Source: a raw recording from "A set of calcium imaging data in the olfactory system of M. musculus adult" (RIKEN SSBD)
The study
The authors use in vivo two-photon GCaMP imaging in adult mice, from sensory neurons to mitral/tufted cells, to compare activity during different nasal airflow patterns and odors at several dilutions.

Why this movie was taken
It is one trial of a series pairing acetophenone or guaiacol with periodic or continuous airflow; it was not picked for what it shows. The label indicates acetophenone 1:100 with continuous airflow replacing sniff pulses; the odor itself may be pulsed. The signal is inferred to come from mitral/tufted cell dendrites in glomeruli; the GCaMP variant is not recorded. Both panels show the same 509 x 24 µm strip (0.66 µm per pixel, enlarged 3x). Top: gray fluorescence, fixed contrast. Bottom: dF/F against the mean of 47-52 s, blurred by 4 µm: black no change, red +30%, yellow +80%, white +150% or more, blue -25%, cyan -50%. Frames are 0.106 s apart, each the mean of 3 scans, covering 47.0-68.8 s of a 76 s recording. Stimulus times are not recorded; odor onset near 54 s is only inferred from other trials. Detector offset, motion and bleaching are uncorrected.

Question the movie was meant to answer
Does fluorescence change around the presumed odor time under continuous airflow, and if so where, when and in which direction?

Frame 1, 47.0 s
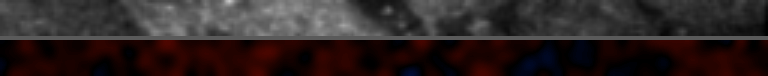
The strip most likely crosses the glomerular layer of the olfactory bulb, where mitral and tufted cells spread their apical dendrites into tufts. In each glomerulus, those tufts receive glutamate from sensory axons that share one odorant receptor, while periglomerular and short-axon cells provide inhibition. GCaMP reports dendritic calcium, so excitation should brighten a whole tuft and inhibition can dim it below its resting level. Sniffing normally packages this input into bursts, and olfactory sensory neurons are also known to respond to airflow pressure itself. Here continuous flow removes the imposed sniff rhythm, so the trial asks what acetophenone drives without it.

For now the dendrites appear to be at rest, about 7 s before the presumed odor. GCaMP fluorescence is broad and finely textured, strongest in one wide stretch that probably contains one or more glomeruli. It is interrupted by darker gaps, perhaps vessels or borders between glomeruli, one of them holding a few bright points that could be small processes or cell bodies. Calcium signal sits slightly above the baseline mean along most of the strip, with a few weak dips, and no glomerulus-sized patch stands out. This widespread small excess could be spontaneous activity shared between tufts, but slow bleaching or brain motion would look similar.

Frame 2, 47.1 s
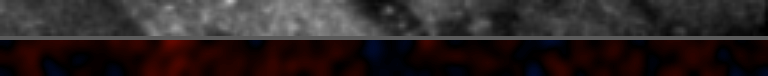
The mitral and tufted cell dendrites remain at rest, with no calcium event over this tenth of a second. The weak excess above baseline persists along much of the strip, but its fine pattern has reshuffled. Small patches have faded or dipped, and a slightly stronger one, about 7% up, sits near one edge of the bright, probably glomerular stretch, while the resting fluorescence keeps the same texture.

Patches a few micrometres wide that come and go between frames are most simply photon noise, since the tissue shows no measurable sideways shift. Speed alone cannot exclude biology, because the GCaMP variant, and so its decay time, is unknown. The new dip beside the dark gap is a small change in dim tissue and gives no good evidence of inhibition. What may be biological is the shared, slow part of the excess, though bleaching still explains it equally well.

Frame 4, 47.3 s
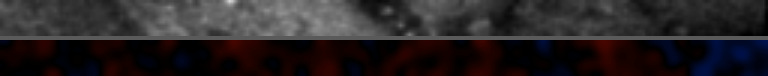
The mitral and tufted cell dendrites still show no clear response, but the dim far end of the strip, beyond the last dark gap, drops a few percent below baseline. The dip covers about 50 µm, roughly the scale of a glomerulus or part of one, and is still there a frame later, so it is more coherent than the earlier speckle. Local inhibition or a lull in spontaneous sensory input could lower resting calcium in a tuft this way. At only about 4% it remains small, and one dip cannot show which. Tissue movement is a poor explanation, since the fluorescence pattern stays in place on both sides of the gap, although a small change of depth would escape notice.

Over the bright, probably glomerular stretch, the weak excess has largely broken into patches near baseline, leaving about 2% on average. That loss is too abrupt for bleaching, so brief fluctuations, from noise or from shared dendritic activity, now fit better than a slow drift.

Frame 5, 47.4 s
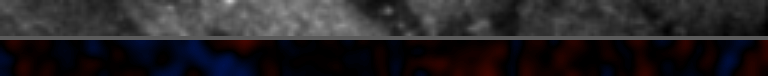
The mitral and tufted cell dendrites still show no convincing response. The far-end dip lasted two frames, about 0.2 s, and has now mostly gone, with calcium signal there back to mixed patches around baseline. That is too brief to suggest sustained inhibition of a tuft, though a short fluctuation in its activity is possible.

A new weak dip, about 2-3% on average, slants across the near side of the bright, probably glomerular stretch. Periglomerular inhibition could lower calcium in part of a tuft, but a change this small is close to the noise. Movement is not needed to explain it, because the dark notch beside the dip and the surrounding texture stay in place. The rest of that stretch sits close to baseline, and a faint excess remains beyond the dark gap. Both directions of change are therefore still within resting flicker, against which any odor response must be judged.

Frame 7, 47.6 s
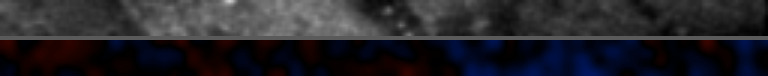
The mitral and tufted cell dendrites still show no convincing response, although the dimmer half of the strip, beyond the gap with the bright points, has swung from a faint excess to a weak dip of about 3-5%. The change covers roughly 150 µm and crosses a dark border, so it does not follow the outline of a single glomerulus. Short-axon cells can spread inhibition across several glomeruli, and two neighbouring tufts could also dip together by chance.

The tissue pattern does not shift sideways as the signal swings, so brain movement is not supported, though a small depth change cannot be excluded. The far-end dip 0.3 s earlier had a different extent, and two dips do not establish a rhythm. In the bright, probably glomerular stretch, the slanting dip has shrunk to a faint patch and the rest stays near baseline, so resting calcium there seems unchanged.

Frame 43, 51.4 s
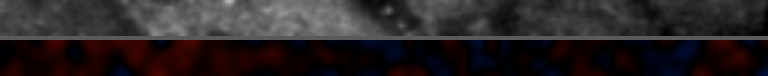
The mitral and tufted cell dendrites still look unresponsive after nearly four more seconds, with the presumed odor a few seconds away. Their resting flicker nevertheless has structure. Calcium signal rises and falls by about 2-5% in each compartment, with parts of the same compartment moving together while neighbours across a dark border mostly do not. Photon noise would not be shared across a tuft, and whole-brain movement would not stop at these borders. Spontaneous activity shared within a glomerulus is therefore likelier, though depth movement cannot be fully excluded.

The present weak excess over the near end and the near part of the bright, probably glomerular stretch fits this flicker, since parts of both were slightly below baseline half a second earlier. The dimmer half swung from weak excess to dip and back within 0.6 s, but no steady rhythm emerges. Resting fluorescence keeps its texture and brightness, and the missing deficit late in the baseline window weakens the bleaching explanation in the first notes.

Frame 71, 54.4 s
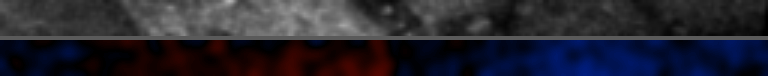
The mitral and tufted cell dendrites may be starting to respond near the presumed odor time, but one frame cannot establish it. Calcium signal in the bright, probably glomerular stretch sat weakly below baseline for most of the preceding 0.6 s, then rose by about 9% within 0.1 s to a weak excess that stops at the dark gap. That step is larger than any this stretch made at rest, so early sensory excitation is possible, although the level it reaches is still within resting flicker.

The dimmer half shows the deeper change, a dip of about 5-8% over roughly 170 µm. It was first weak between two dark borders, a glomerulus-sized span, then deepened there and spread to the far end. At 8% below baseline that span is lower than at any earlier moment, and the tissue stays in place, so this is a better candidate for inhibition than earlier dips. Periglomerular or short-axon cells recruited by the first sensory input could cause it, as could reduced sensory drive. Only a dip that persists would support suppression.

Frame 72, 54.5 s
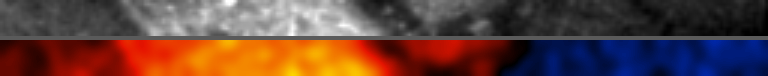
The mitral and tufted cell dendrites are now clearly excited, in the first change well beyond resting flicker. Calcium across the whole bright, probably glomerular stretch jumps within 0.1 s from weak excess to about 40-65% above baseline, while its fine structure brightens in place, which tissue movement would not explain. The previous frame's weak excess here was therefore probably the leading edge of this response. Sensory axons are likely releasing glutamate onto the tufts, with external tufted cells and dendritic coupling known to help recruit a tuft as a unit. At about 160 µm wide the stretch may hold more than one glomerulus, since the median effective diameter in the mouse is near 78 µm (PMC12686850). Timing favours odor, but a change in airflow pressure remains possible.

Beyond the dark gap, the small neighbouring tuft rises by about 22%. The near end's smaller rise, about 13% and strongest beside the stretch, could include scattered light. The wider region beyond the tuft stays about 8% below baseline, and the far end deepens from about 5% to 11% below. This second frame of suppression beside excited tissue makes lateral inhibition more plausible but unproven.

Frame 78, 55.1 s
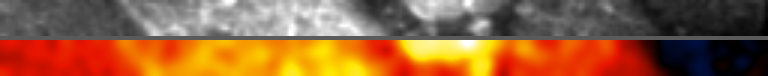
Separate glomeruli now take turns: their mitral and tufted cells are excited with different delays, and the earliest one is already starting a second rise. Calcium in the large bright stretch peaks near 54.6-54.7 s at about 85-90%, falls to about 20% by 54.9 s, then rebounds to about 65%. The small neighbouring tuft reaches at least 150%, and the wider region beyond it swings from a dip to about 110% by 54.8 s; both are now declining. Staggered sensory input and periglomerular inhibition probably shape this timing. The roughly 0.6 s between rises may reflect pulsed odor or breathing, but two rises do not establish a rhythm.

The near end peaks at about 50% and stays raised while the bright stretch falls, so it probably has its own response rather than only scattered light. The far end stayed about 10% low until 54.8 s, sharply bordering excited tissue, then drifted toward baseline, which favours brief suppression. The stretch loses three quarters of its signal within 0.3 s, so excitation there ends abruptly and this indicator can follow it.

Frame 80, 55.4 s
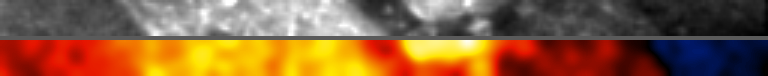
The glomeruli remain out of step: the mitral and tufted cells of the large bright stretch complete their second rise while those beyond the dark gap pass through a trough. Dendritic calcium in the stretch peaks near 90% at 55.3 s, then slips to roughly 70%, so the second excitation is about as strong as the first. The small tuft falls from its ceiling of at least 150% to about 95% at 55.3 s, exactly as the stretch peaks, and is already climbing again to about 110%. It is therefore cycling too, on a high floor that suggests strong remaining input or incomplete calcium clearance between rises.

The wider region drops from about 40% to 15-20% within 0.1 s, then levels off, while the far end falls again to about 6-8% below baseline and holds. The far end was also low during the stretch's first rise, so "brief suppression" should be revised to a possibly recurring one. Short-axon and periglomerular cells driven by the active glomeruli could cause this, with differently timed sensory input adding to the stagger. Tissue movement is unlikely, because the neighbouring compartments change in opposite directions while their texture stays in place.

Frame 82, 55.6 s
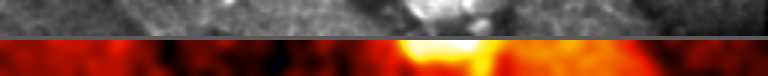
The mitral and tufted cells of the glomeruli swap activity again, repeating the order of the first cycle. Dendritic calcium across the large stretch collapses from about 70% to 35%, then to under 10% within 0.2 s, deeper than the trough after its first rise. Meanwhile the wider region beyond the small tuft climbs from 15-20% to about 45-50%, mostly in the first 0.1 s, and the small tuft climbs with it from about 110% to 135%. Tissue texture stays in place, so these opposite changes argue against movement as their main cause.

Such a synchronous fall suggests that sensory drive to the stretch stopped, perhaps helped by periglomerular inhibition. The small tuft and the wider region now share one phase, about half a cycle after the stretch, so their input or the local circuit delays them alike. The far end climbs from its dip to about 10% above baseline as the stretch shuts off, as after the first rise; this supports recurring suppression linked to the stretch's activity, though delayed sensory input could also lift it. Two similar cycles make rhythmic drive, from pulsed odor or breathing, more plausible despite continuous airflow.

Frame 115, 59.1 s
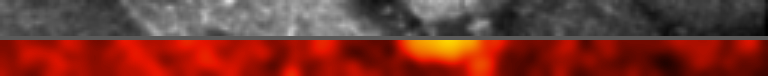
The mitral and tufted cells now follow a sustained rhythm, but their glomeruli no longer contribute equally. Dendritic calcium in the large stretch still rises to about 75% above baseline at 58.9 s and falls to about 25% by 59.1 s, with peaks a steady 0.60 s apart. No such rhythm existed at rest, and the spacing matches the artificial sniffs of this series' periodic trials, so pulsed odor is likelier than breathing. The small tuft cycles in antiphase, its peaks fading from over 100% to about 80%, and the wider region falls in step with it to about 25%. Unequal sensory adaptation or growing inhibition could explain this selective weakening; bleaching would not spare the stretch.

While the stretch peaks, the wider region dips about 3-6% below baseline, then recovers as it shuts off, consistent with rhythmic lateral inhibition or a gap in its own input. The far end does the opposite of adapting. It still sinks each time the stretch peaks, but its whole level climbs, so that it now swings between about 2-10% and 15-20% above baseline. Recurring inhibition may thus persist beneath slowly recruited excitation. The near end stays about 15-25% up with a weaker rhythm.

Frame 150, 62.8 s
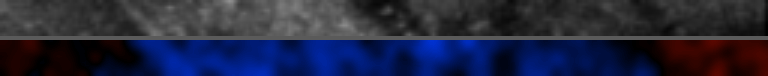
The mitral and tufted cells of the driven glomeruli lose their rhythm and swing into suppression. Dendritic calcium in the large stretch makes two more rises, the last to about 60% at 60.1 s. When another would be due, near 60.7 s, it instead plunges to about 30% below baseline, then recovers to roughly 12% below by 61.6 s and stays near there. The small tuft peaks last at about 60.4 s, crosses baseline near 60.9 s and settles 15-19% low; the wider region sinks only 3-7%. Odor drive has probably ended, though the offset is unrecorded.

The stretch's plunge and partial recovery within about 1.5 s point to a neural change. Lost tonic sensory release, after-hyperpolarization or periglomerular inhibition could cause it; in awake mice, spontaneous and airflow-evoked sensory firing helps set basal glomerular activity (PMC13116878). Vessel dilation may add to the slower deficit. Uniform bleaching fits poorly, because the near end returns to baseline and the far end stays above it.

The far end remains about 10-20% raised after the rhythm stops, with peaks near 61.1 and 62.3 s, and falls to about 5-7% by the end. These peaks do not keep the former beat. Slowly recruited excitation or release from lateral inhibition could sustain it.

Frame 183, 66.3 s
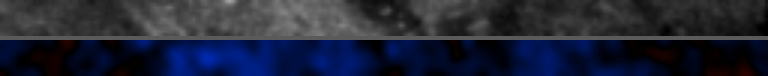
The mitral and tufted cells of the driven glomeruli are slowly recovering toward rest, and no rhythmic excitation returns over many former cycles. The small tuft recovers most, from about 16% below baseline to within about 5% of it, while the large stretch remains roughly 10% low, deepest in its near part, and the wider region about 6% low. Suppression that outlasts the last observed rhythm by seconds is long for a single inhibitory burst or after-hyperpolarization. Reduced tonic release from sensory axons, prolonged inhibition or slow vessel dilation therefore seem likelier, though GCaMP alone cannot separate them.

The far end rises once more, to about 13% at 63.2 s, stays mostly 3-8% raised until about 64.5 s, and then flickers around baseline. Its excitation thus fades over seconds, without keeping the former rhythm, and outlasts every other response here. The near end stays within a few percent of baseline throughout. Bleaching may contribute a few percent to the remaining deficits, but it cannot explain the small tuft's recovery.

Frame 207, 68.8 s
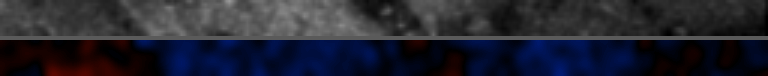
The mitral and tufted cells of the driven glomeruli keep returning slowly toward rest, and no rhythmic excitation reappears. Dendritic calcium in the large stretch recovers unevenly to about 5% below baseline, while the small tuft flickers within about 3% of it. The wider region stays about 6% low. Glomeruli thus recover at different rates, which a uniform loss of fluorescence would not explain. Lower tonic sensory release or slow vascular effects remain likelier than a single inhibitory burst.

The far end rises weakly, by about 5-6%, for some 0.2 s and then fades. It stops near the border that bounded the far end's earlier elevation, so spontaneous activity confined to one glomerulus is possible, but the rise is barely beyond resting flicker. A thin excess of a few percent persists at the near edge of the large stretch, where slight tissue drift across the bright border is likelier than local excitation. The near end's wider excess appears only in the last frame, so it is not evidence of a response.

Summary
In an olfactory bulb glomerulus, sensory axons excite mitral and tufted cell dendrites, local interneurons inhibit them, and GCaMP reports their calcium. From 47.0 to about 54.4 s these dendrites showed only weak flicker of a few percent. It was shared within compartments but stopped at their borders, so it is probably partly spontaneous glomerular activity rather than noise or movement alone. At 54.5 s the large bright stretch, probably one or more glomeruli, jumped to about 40-65% above baseline. A small neighbouring tuft then reached at least 150%, and the wider region beyond reached about 110% by 54.8 s, after dipping about 8%.

The stretch made ten rises 0.60 s apart, the last at 60.1 s. The small tuft and wider region cycled about half a period later. Tuft peaks shrank to around 80% and the wider region's to about 20%, while the stretch still reached about 60-75%. The far end first fell 11-12%, then climbed over the train to peaks near 20%.

When another rise was due, the stretch plunged to about 30% below rest at 60.8 s and recovered to 12% below by 61.6 s. It was still about 5% low at 68.8 s; the small tuft fell 15-19% and nearly recovered. The far end stayed raised until about 64.5 s.

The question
Fluorescence clearly changes near the presumed odor time, as 54.5 s against 47.0 and 47.6 s shows. The stretch, small tuft and wider region increase strongly and rhythmically until about 60.5 s; 59.1 s shows the small tuft near a peak. The far end decreases first, then increases. A decrease follows in the driven glomeruli (deepest at 60.8 s, still present at 62.8 s).

Continuous airflow removed the resting rhythm but not the odor-time rhythm. In a companion periodic-airflow trial the stretch already swings about 25% either way every 0.6 s before odor; here it does not. Another acetophenone trial under continuous flow repeats this pattern, and two guaiacol trials also give ten beats but drive the stretch harder, the small tuft less, and do not excite the far end. This favours pulsed odor, with an odor-dependent pattern, over breathing or pressure alone. Stimulus times and a blank are still missing.

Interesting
1. Neighbouring glomeruli peak half a cycle apart. Receptor affinity, sensory delay or interneuron inhibition could set this timing. I am confident of the offset, not its cause. Record odor valve and respiration, image sensory axon terminals alongside the dendrites, then block inhibition locally.

2. During the same pulses the small tuft and wider region adapt, the stretch nearly holds, and the far end builds up. Adapting, facilitating and suppressive glutamate input is known in mouse glomeruli (PMC8059884), and habituation to a 30-s odor was traced mainly to the periphery (PMC4585128). The difference is secure, its source here unknown. Compare axonal calcium and glutamate release across dilutions, with GABA-B receptors blocked.

3. The stretch undershoots sharply at the end of the rhythm, then stays low for seconds. The sharp phase, also seen in the companion continuous-flow trials with both odors, is probably neural: lost tonic sensory drive, after-hyperpolarization or inhibition. Vessel dilation or bleaching may add to the slow phase. In other work, suppressed mitral/tufted calcium nearly always came with suppressed glutamate (PMC8059884), which favours lost input. Repeat trials with a calcium-insensitive reference fluorophore, glutamate and vessel imaging, and electrical recordings.

